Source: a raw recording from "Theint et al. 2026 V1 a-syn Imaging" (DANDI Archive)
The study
The authors inject primary visual cortex (V1) of Thy1-jRGECO1a mice with alpha-synuclein pre-formed fibrils, which seed aggregates like those of Lewy body dementias, or with a control solution. They image the awake mice through a cranial window over the following months, to ask how cortical alpha-synuclein pathology affects spontaneous and visually evoked neuronal activity.

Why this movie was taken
It is one of many recordings at successive months, with a black screen or drifting gratings. Here the head-fixed mouse faces a black screen, with no stimulus, 5 months after injection; the file does not say which injection it got. Nobody chose the clip for its content, so it may be uneventful. Upper layers of V1; jRGECO1a brightens when neurons and their processes fire and does not report aggregates. Left: fluorescence, fixed contrast. Right: same field, dF/F against each pixel's 30th percentile, 0% (black) to +60% (white); faint flickering grain is photon noise. 150 frames, 0 to 59.6 s, 0.4 s apart, each averaging 4 raw frames (10 Hz), so fast events are blurred. Smoothed and rigidly aligned; motion in depth remains, bleaching uncorrected. Pixel 1.1 µm; each panel about 410 µm wide. Picture may be rotated or mirrored.

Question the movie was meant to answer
What spontaneous activity, if any, do neurons and their processes in this field show, where and when?

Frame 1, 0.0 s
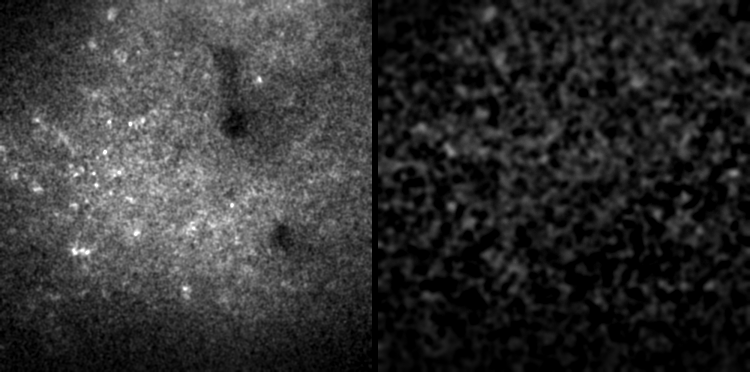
Upper-layer V1 here combines a dense neuropil, the felt of dendrites, axons and synapses from jRGECO1a-expressing neurons that gives the diffuse glow, with faint round profiles about 10 µm across that are probably cell bodies. Cell bodies are hard to make out in a single frame because the indicator stays out of the nucleus and resting calcium leaves it dim. The plane is therefore probably in upper layer 2/3 rather than purely layer 1, though the depth is not given. The elongated and round dark gaps are probably blood vessels, whose plasma and red cells carry no indicator. The small bright puncta, some in a short row, are probably jRGECO1a stored in lysosomes, where it is known to collect as bright, non-responsive dots (PMC4846379; also in Thy1-jRGECO1a mice, PMC6181368), or lipofuscin; only spots that flare and fade can be called active.

When a neuron fires, calcium enters through voltage-gated channels and binds jRGECO1a, which brightens quickly. In Thy1-jRGECO1a mice the signal then halves in roughly 0.1–0.2 s (PMC6181368), so a short burst can fill just one of these 0.4 s frames. With a black screen, any activity should come from recurrent cortical circuits, thalamic input and arousal. The study asks whether seeded alpha-synuclein changes such activity, but this animal's injection is unknown and one clip cannot show it.

At this moment the network looks quiet: dF/F is mostly near baseline, with only weak grain and a few faint spots that a single frame cannot separate from photon noise.

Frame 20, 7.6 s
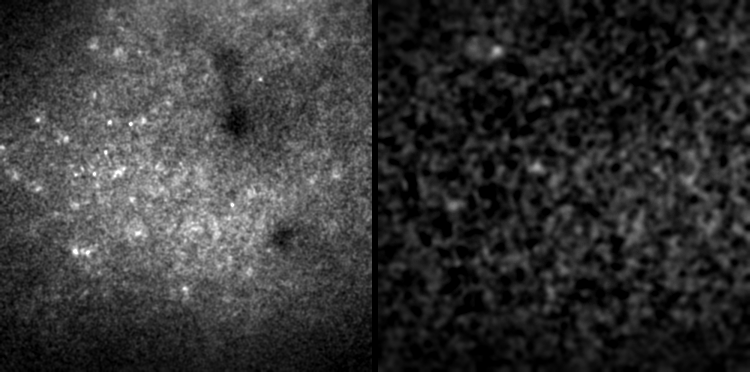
One neuron fires strongly in otherwise sparse activity. Beyond the large vessel a compact profile about 11 µm across jumps from baseline at 2.0 s to more than double its resting fluorescence at 2.4 and 2.8 s, then falls to about +80% at 3.2 s and +30% at 3.6 s. This graded fall is what jRGECO1a should show as calcium is pumped out after a burst of spikes. The size fits a small cell body, whose shape at 3.2 s, brighter at its edge than in its middle, suggests a dark nucleus.

A second site, at the edge of a faint round profile far from the first, fires repeatedly rather than staying raised: it flares at 4.0 s, is near baseline at 4.4–4.8 s, returns at 5.2 s and is brightest at 6.8–7.2 s. Two other profiles, one about 60 µm from it and one beyond the large vessel, also flare at 6.8 s, which hints at shared drive. Another profile beyond the vessels brightens at 3.6 s. The row of bright puncta barely changes, which favours stored indicator or lipofuscin.

The neuropil signal falls by about 5% between 5.6 and 6.8 s and rises again by 7.2 s. Most bright puncta keep their brightness meanwhile, so a real change in calcium across many processes is plausible.

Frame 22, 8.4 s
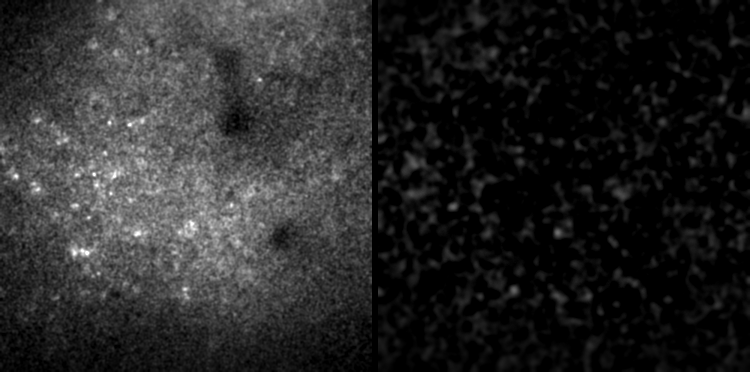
The neuropil signal falls by about 8% between 7.6 and 8.4 s, in every part of the field. This is probably a real drop in calcium, as ongoing synaptic and spiking activity in local dendrites and axons wanes. jRGECO1a is fast enough, since its signal halves in under 0.2 s in these mice (PMC6181368), and the bright, presumably inert puncta mostly keep their brightness, which a displaced focal plane or a loss of illumination should have changed. The near-black dF/F looks like silence but reflects only this modest fall below the usual baseline.

A faint ring that becomes visible is perhaps the rim of a cell body, easier to see against dimmer neuropil; a small movement in depth cannot be ruled out for such weak profiles.

The repeatedly firing site seen earlier is still raised at 8.0 s and near baseline at 8.4 s, consistent with the end of one of its bursts. The few weak spots left at 8.4 s appear in one frame only and are not convincing transients.

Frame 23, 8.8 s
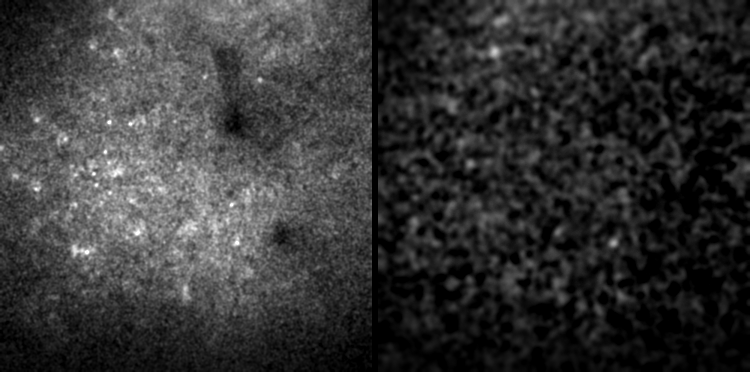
The neuropil calcium signal rebounds by about 7% within 0.4 s over the cluster, the tissue near the large vessel and the middle of the field, while the tissue beyond the vessels returns only to its baseline. A volley of input shared by many local dendrites and axons could raise jRGECO1a this fast, and the uneven recovery would then reflect regional differences in that input. The bright puncta stay at about their usual brightness, so neither refocusing nor a change in illumination explains the rebound well, although weak profiles are too noisy to exclude slight tilting.

The repeatedly firing site at the edge of a faint round profile flares again, about 40% above its baseline after its lull at 8.4 s, so at least one neuronal structure is active during the rebound. A second spot, near the smaller vessel, brightens by a similar amount. It was already rising at 8.4 s, and a dendrite, bouton or small cell body could produce it.

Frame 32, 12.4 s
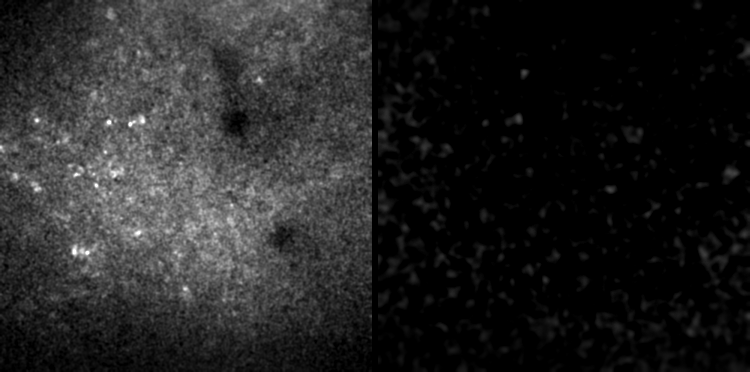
The strongest event of this interval is a neuron firing well beyond the large vessel. A compact profile about 9 µm across rises from 10.8 s, reaches about 70% above its baseline at 11.6 s and is back near baseline by 12.0 s, a time course that fits a short burst read by fast jRGECO1a.

A second structure, at the end of the upper row of puncta, fires just afterwards. It is absent at 11.2 s, faint at 11.6 s, peaks at about +40% at 12.0 s with a short tail to one side, and halves by 12.4 s. Its steady neighbours brighten little, so calcium influx into a small cell body, dendrite or bouton is more likely than a focus change.

The neuropil brightens modestly at 10.4 s, by about 6% around the large vessel and less elsewhere, and has faded by 11.2 s. Local dendrites and axons receiving shared input could do this.

At 12.4 s the neuropil falls by about 5% within 0.4 s everywhere. The bright puncta mostly hold their brightness, the upper row included, so a synchronous fall in calcium is likelier than a displaced plane. The punctum beside the large vessel also dims, but its signal varies this much at other times.

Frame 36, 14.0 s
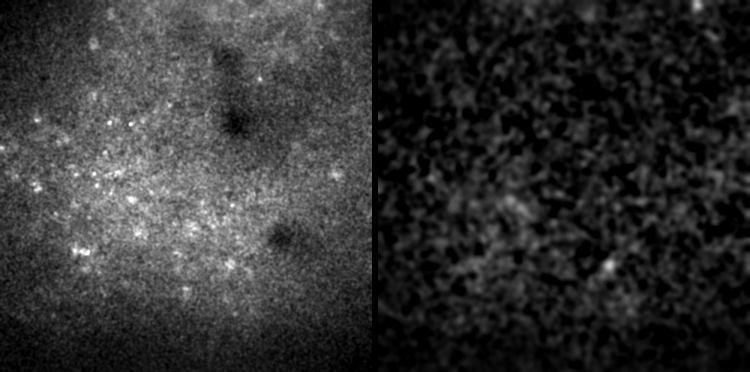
The neuropil signal returns in steps between 12.8 and 14.0 s and stays uneven. It is strongest in and around the punctate cluster, where a broad patch is about 6% above its usual level at 13.6 and 14.0 s while the tissue around the large vessel is still near or below its own. Shared synaptic input to local dendrites and axons is the likely cause, since the bright puncta keep their brightness through the rise.

The clearest firing structure lies about 65 µm from the smaller vessel, on the side toward the cluster. It jumps from near baseline at 13.2 s to more than 50% at 13.6 s and is still near 50% at 14.0 s. It is about 10 µm across, so a small cell body or a dendrite cut across is likely. Sustained brightness over two frames points to a burst longer than the indicator's own decay; its decay is not yet seen.

Two spots at 13.2 s also look active. The one in the cluster rises at 12.8 s and is mostly gone by 13.6 s, while the one toward the smaller vessel remains visible at 13.6 s.

The end of the upper row, which flared at 12.0 s, is dim by 14.0 s while its neighbours stay sharp. That is expected if it holds responsive indicator and has simply returned to rest.

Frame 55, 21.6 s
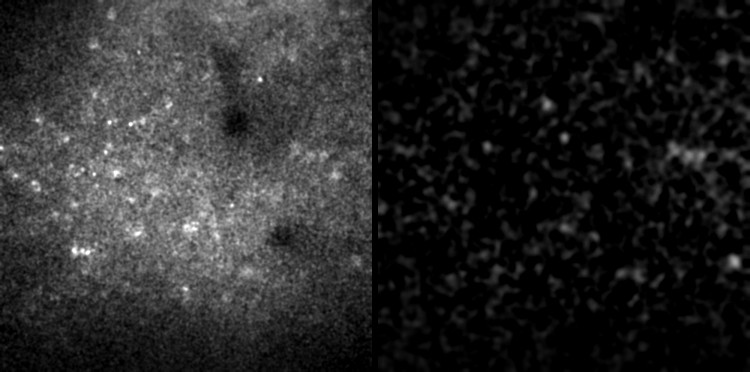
Neurons fire sparsely but in loose groups here. At 14.8 s, on a broad neuropil rise, several compact profiles flare together, four of them by 40–70%: two close together on the far side of the upper row from the cluster, one between that row and the cluster, and one at the edge of the field beyond the cluster that peaks at 15.2 s and decays by 16.0 s.

A second group fires at 17.2–17.6 s. One profile lies beyond the large vessel and one between the cluster and the smaller vessel, each more than 50% above baseline in both frames and then falling; a third, beside the row, is brightest at 17.2 s. The neuropil rises too, and the brighter puncta do not change, so shared input probably recruits these neurons and the surrounding processes together. The profile toward the smaller vessel fires again at 19.6 s.

A site just beside the cluster brightens at 15.6–16.4, 17.6 and 19.2 s with returns toward baseline between, so it fires repeated bursts. Another near it flares at 20.4–20.8 s.

Beyond the vessels, what looks like a row of spots about 40 µm long at 21.6 s coincides with neighbouring round profiles already faintly visible. They are probably adjacent cell bodies, weakly brightened, rather than one process.

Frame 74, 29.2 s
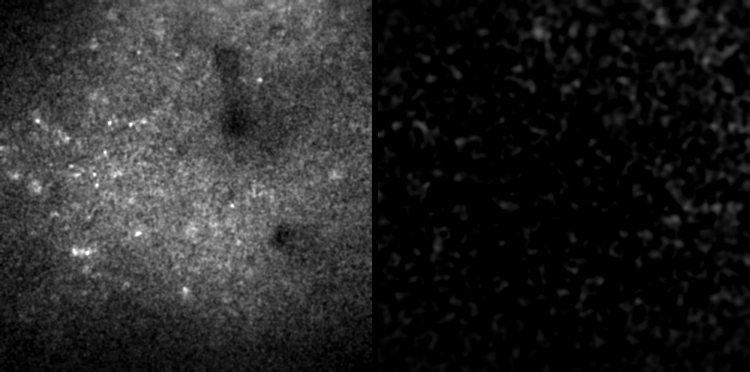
One neuronal structure at the end of the upper row of puncta fires strongly, with both phases of its transient visible. It rises at 25.2 s, peaks near 45% at 25.6 s in raw fluorescence as well, and falls through 26.0 and 26.4 s to baseline by 26.8 s. Its row neighbours stay sharp without flaring, so calcium influx during a burst is much likelier than refocusing. It is the same site that flared at 12.0 s, about 10 µm across, so a small cell body or thick dendrite is active there on separate occasions.

Earlier, at 22.0 s, a site between the row and the cluster peaks near 57%, having been raised from 21.6 s and decaying at 22.4 s, and the site beside the cluster flares briefly again.

The neuropil then falls to its lowest level so far, about 12% below the usual level at 23.2 s, and rebounds by 8% within 0.4 s at 23.6 s. A sharp one-frame rise of about 8% follows at 26.8 s, gone at 27.2 s, and a separate, slower rise peaks near 28.4 s and fades by 29.2 s. Bright puncta do not dim in the troughs, so shared input to many processes, perhaps linked to arousal, is the better explanation.

The weakly brightened profiles beyond the vessels are back near baseline by 22.0 s.

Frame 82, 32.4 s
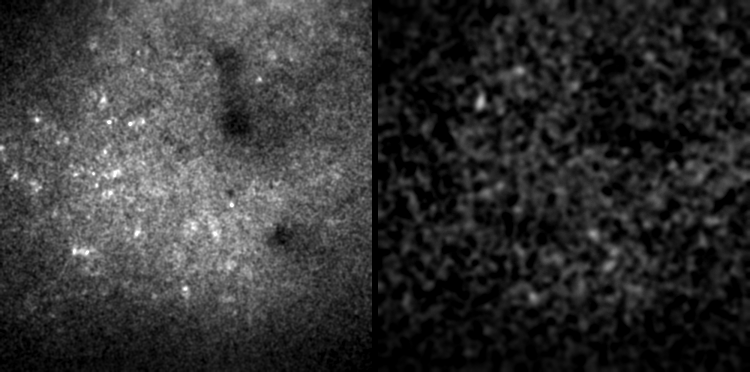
A small structure on the far side of the upper row of puncta from the main cluster, about 40 µm from the row, fires briefly. It flares to about 65% at 30.8 s, falls to about 40% at 31.2 s and is at baseline by 31.6 s, a graded time course that fits jRGECO1a reporting a short burst. It is the same site that flared at 14.8 s. At 32.4 s a separate spot about 20 µm away brightens, clearly in raw fluorescence too, while the row stays sharp. The two could be neighbouring small cell bodies or segments of one process, but nothing is seen linking them. A site in the cluster also flares, more weakly, at 30.0 s.

The neuropil swings widely: it is raised around the cluster at 30.4 s, falls to about 12% below its usual level across the field at 31.6 s, and then rises by about 15% in two steps to 32.4 s, starting toward the smaller vessel. The bright puncta do not dim in the trough, so a lull in the activity of local dendrites and axons followed by renewed shared input explains this better than movement in depth.

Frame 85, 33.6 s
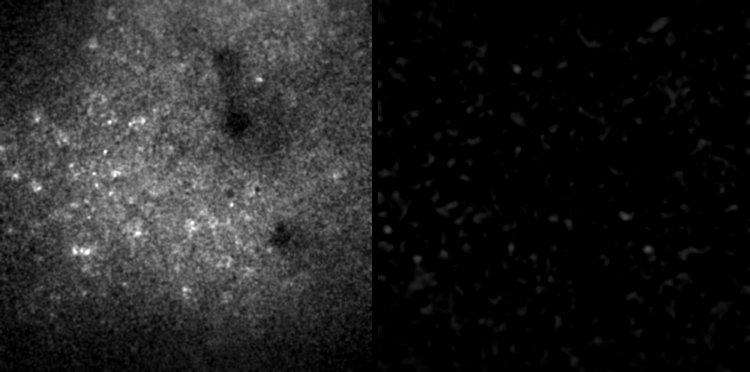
Another neuronal structure probably fires briefly beyond the vessels. At 32.8 s a compact, two-lobed spot about 10–15 µm long rises to about 50%, with a matching brightening in raw fluorescence; it is absent at 32.4 s and near baseline by 33.2 s. The same place flared at 3.6 s. A fall this complete within one 0.4 s frame needs no movement: in Thy1-jRGECO1a mice the signal halves in under 0.2 s (PMC6181368), so a short burst in a small cell body or dendrite fits. One bright frame still cannot give a decay curve, which leaves this less certain than transients that span several frames.

The broad neuropil rise peaks at 32.8 s and then falls by about 13% through 33.2 to 33.6 s. Waning shared input explains this graded decline, because few of the bright puncta dim with it. A small dark gap about 60 µm from the smaller vessel, perhaps a capillary, stands out at 33.6 s.

The 32.4 s spot beside the upper row is gone at 32.8 s while the row stays sharp, which also fits a single short burst.

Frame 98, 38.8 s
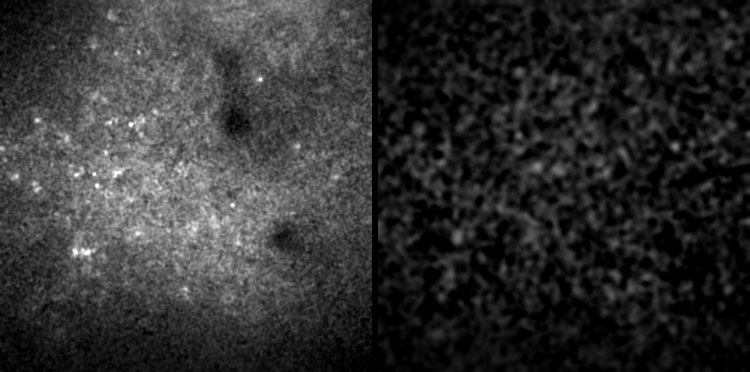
A neuron beyond the vessels probably fires at 38.0 s. A profile about 9 µm across, lying directly against a steadily bright one, rises to about 55%, falls to about 20% at 38.4 s and is at baseline by 38.8 s, a short decay that fits a brief burst. It lies some 30 µm from the two-lobed source of 32.8 s, so it is a different structure.

Three other sites fire earlier. At 34.8 s the end of the upper row flares, for at least the third time, and is still raised at 35.2 s; in the same frame the profile far beyond the large vessel that fired at 11.6 s brightens by about 50%. A spot between the cluster and the smaller vessel rises at 34.8 s, peaks at 35.2 s near 50% and is halved by 35.6 s, before the neuropil reaches its trough. Its decay is therefore readable and fits a burst.

The neuropil rises by 34.8 s, falls to about 10% below its usual level at 36.0 s and climbs again by 38.8 s. Only one of the bright puncta dims in the trough and several are brighter, so changing shared input is more likely than repeated depth shifts. The capillary-like gap can still be made out through this interval.

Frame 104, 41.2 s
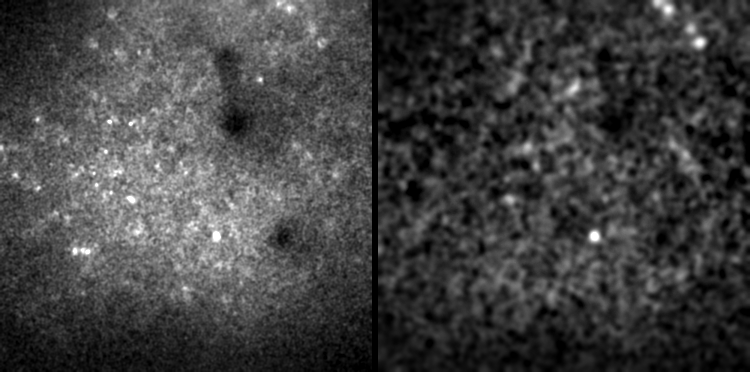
Several neurons fire together as the neuropil reaches its highest level so far, about 10% above usual at 41.2 s. Between the cluster and the smaller vessel, the profile that fired at 17.2 s does not stand out at 40.4 s, rises to about 60% at 40.8 s and stays bright and compact, about 11 µm across, at 41.2 s. It is equally obvious in raw fluorescence while puncta nearby stay steady, so a burst in a small cell body is likely; its decay is not yet seen.

A site between the cluster and the large vessel, the one that flared at 20.4 s, is raised from 39.2 s, peaks at 39.6 s near 65% and stays above 45% through 40.8 s, before weakening at 41.2 s. That is far longer than the indicator's decay, so the neuron fires repeatedly.

At 41.2 s a row of spots about 60 µm long brightens beyond the large vessel. One is a ring about 11 µm across with a dark centre, the form of a cell body whose nucleus excludes the indicator. The row is therefore probably neighbouring neurons active together rather than boutons of one axon. The neuropil also rises steeply at 39.6 s. Because the bright puncta do not follow these rises, shared input is the likely source of both the neuropil signal and the joint firing.

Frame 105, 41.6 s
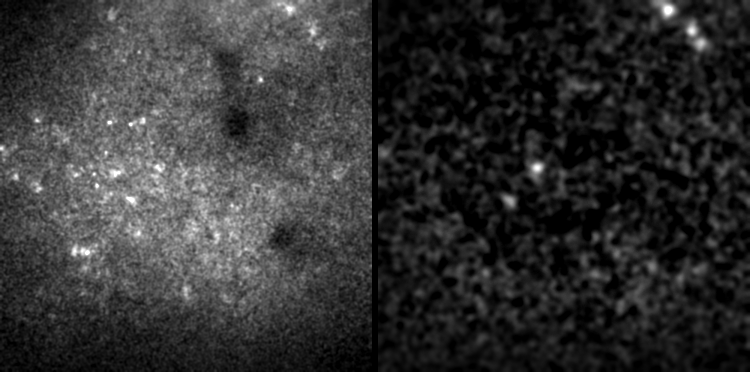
The neuron between the cluster and the smaller vessel loses about half its signal in 0.4 s, from over 50% at 41.2 s to about 25% at 41.6 s, with a weak profile still there in raw fluorescence. That fall is no faster than jRGECO1a's own decay, which halves in under 0.2 s in these mice (PMC6181368), so it fits the end of a burst without any loss of focus. The neuropil falls by about 8% in the same step. Most bright puncta hold their brightness, so shared input probably subsided for both.

The row beyond the large vessel stays bright through this fall, but its members change independently: the one nearest the edge of the field rises further, the middle one rises, and the ring-shaped one weakens. Separate neighbouring cell bodies, each with its own spikes, fit this better than a single process.

The site between the cluster and the large vessel brightens again, from about 35% to 55%. It was active from 39.2 s, so this is another burst in the same neuron rather than a new source. A weaker spot nearby, on a steady punctum, was already present at 41.2 s.

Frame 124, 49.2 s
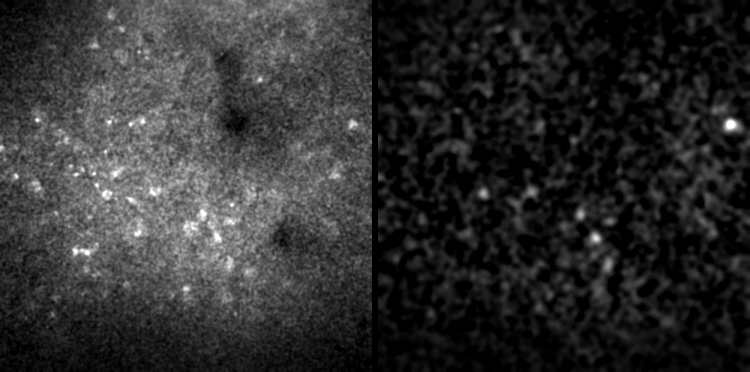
Activity stays high at first: at 42.0 s the bursting site between the cluster and the large vessel peaks again at about 65%, the row beyond that vessel is still raised, and a profile in the cluster flares to about 55%, decaying by 43.2 s. The neuron between the cluster and the smaller vessel, down to 25% at 41.6 s, recovers at 42.0 and fires again at 42.8 s, near 50%. With the neuropil falling by 43.2 s, most of this is over by 44 s, and the row has faded by 42.8 s.

A weaker site near the large vessel, on its far side, climbs to about 50% at 44.4 s and lingers at half that to 46.8 s, probably repeated firing. A structure about 100 µm from the upper row, on the side away from the cluster, rises at 47.2 s, peaks near 65% at 47.6 s and decays by 48.4 s, during a broad neuropil rise. It was also active at 16.4 s.

The profile far beyond the large vessel that fired at 11.6 s is raised at 48.0 s, exceeds 80% at 48.8 s and reaches over 90% at 49.2 s, so it is bursting. In that last frame the cluster profile and the neuron toward the smaller vessel return together, each near 45–50%. Their repeated joint firing, here and at 42.0–42.8 s, suggests common input, though two coincidences cannot prove it.

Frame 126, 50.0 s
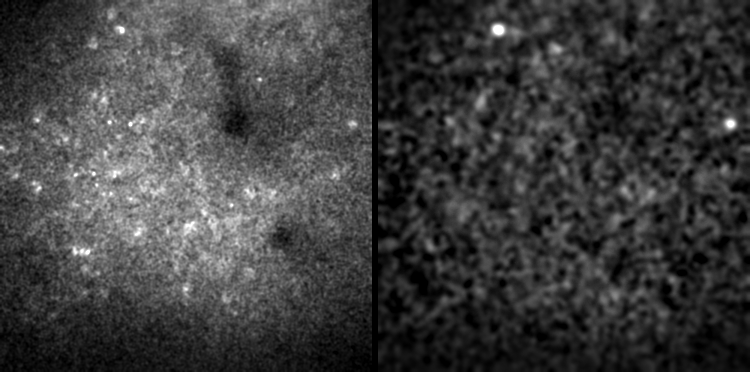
The neuron far beyond the large vessel continues to burst: its signal falls from over 90% at 49.2 s to about 67% at 49.6 s and is still about 73% at 50.0 s. With an indicator that halves in under 0.2 s (PMC6181368), a signal this sustained needs continued spiking, not one burst fading.

A second neuron, the one about 100 µm from the upper row that fired at 47.6 s, fires again. It is already raised at 49.6 s and reaches about 85% at 50.0 s, its largest response so far; no decay is seen yet. Its bright profile is about 9 µm across and curved, so it may be part of a cell body's rim.

Of the pair that fired together at 49.2 s, the cluster profile is back at baseline by 49.6 s, while the neuron toward the smaller vessel falls to about 30% and reaches baseline by 50.0 s. Decay at different rates fits separate bursts better than a plane that the tissue revisits. The neuropil rises by about 7% from 49.2 s to 50.0 s in every part of the field, one of its highest levels, with the bright puncta unchanged, so shared input is the likely cause.

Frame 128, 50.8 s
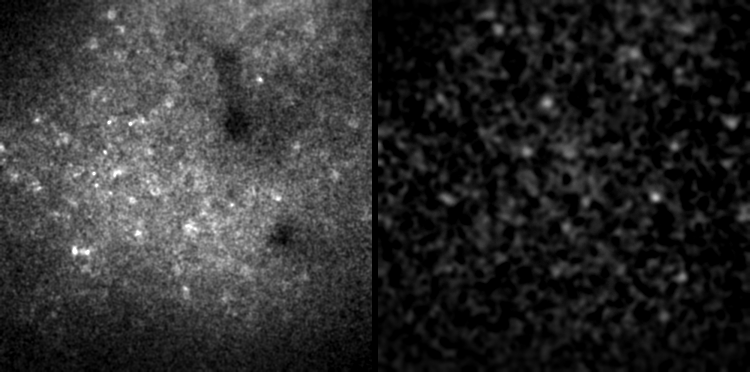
Two neurons complete their transients here. The one about 100 µm from the upper row falls from about 85% to 70% at 50.4 s and 35% at 50.8 s, while its raw signal dims. The one far beyond the large vessel falls over the same frames, from over 70% to about 60% and then 35%. Graded decay at both sites fits calcium clearing as their spiking winds down, and supports the reading that both were firing.

Near the smaller vessel, on the side toward the large one, a profile flares at 50.4 s to about 55% and is near baseline at 50.8 s, when a second one about 10 µm away flares to about 50%. The second also fired at 17.6 s without the first, so these are probably two separate neighbouring structures firing in succession. Weak spots between the upper row and the large vessel at 50.8 s are not secure.

The neuropil falls steadily, from about 8% above its usual level to near it by 50.8 s. The bright puncta keep their brightness as it falls, so waning shared input is the simplest cause.

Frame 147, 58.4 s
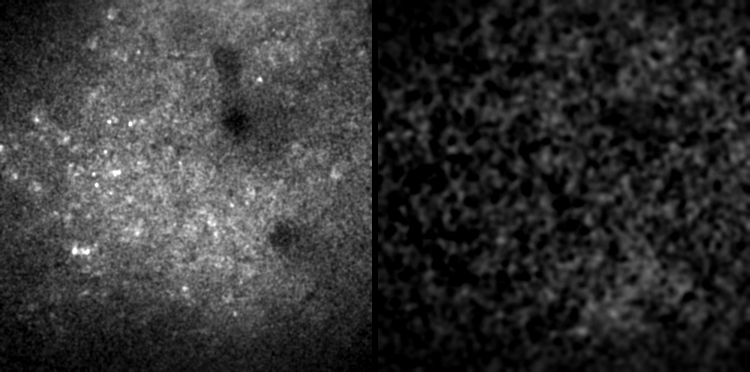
Neurons fire in two further groups here, each on a neuropil rise. At 52.4 s the structure about 100 µm from the upper row and the profile beyond the large vessel, on the field's far side, both reach about 60%, while the neuron farther beyond that vessel is near 45%. At 52.8 s the second of these is still bright, and a profile at the edge of the field beyond the cluster and the neuron between the cluster and the smaller vessel join it. Nearly all are fading at 53.2 s. Most have fired before, several together at 17.2–17.6 s, so the same neurons are recruited again.

After a single strong flare far beyond the vessels at 54.8 s, about 70%, the neuropil falls by 10% within 0.4 s to a trough at 55.2 s, then climbs through 56.8 s. The site between the cluster and the large vessel flares at 55.6–56.4 s, a profile below the line from cluster to smaller vessel reaches about 60% at 56.4 s, and the repeatedly firing site of the first 9 s flares once more at 56.8 s.

At 57.2 s the tissue really is displaced: the bright puncta lose about a third of their contrast together, yet the neuropil changes little. By 57.6 s they have largely recovered, and by 58.4 s only a weak diffuse glow remains, strongest below the smaller vessel.

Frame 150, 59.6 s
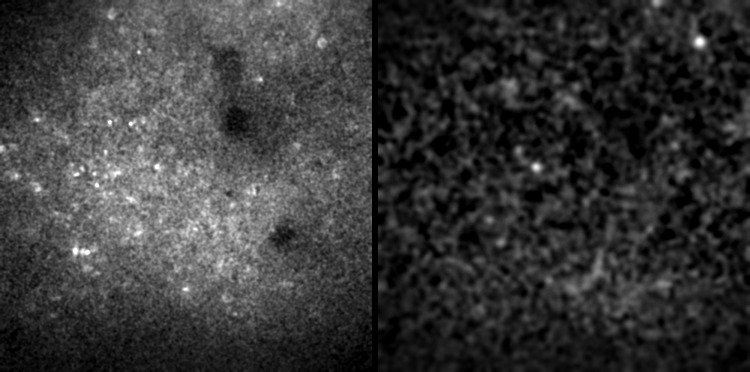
Two neurons fire as the recording ends, both of them sites active before. At 59.6 s the profile beyond the large vessel reaches about 70% and shows as a ring about 11 µm across with a dark centre: a cell body whose nucleus excludes the indicator, and the same one that was lit at 41.2 s. The other, between the punctate cluster and the large vessel, rises to about 55%; it is the site that burst repeatedly at 39.2–42.0 s. A weaker site about 25 µm from it is raised from 59.2 s. No decay can be seen before the clip stops, but recurrence at fixed places and the ring shape favour firing over refocusing. The neuron far beyond the vessels also flares at 59.2 s, near 50%.

A faint streak, perhaps 60 µm long, emerges between the smaller vessel and the cluster in the last frame only. It could be a dendrite or axon, but it is weak and may be neuropil grain.

The neuropil dips slightly at 58.8 s and ends about 5% above its usual level, most raised below the smaller vessel. Overall, this field shows sparse, brief transients in neurons that fire again and again, with more of them active when the neuropil is bright.

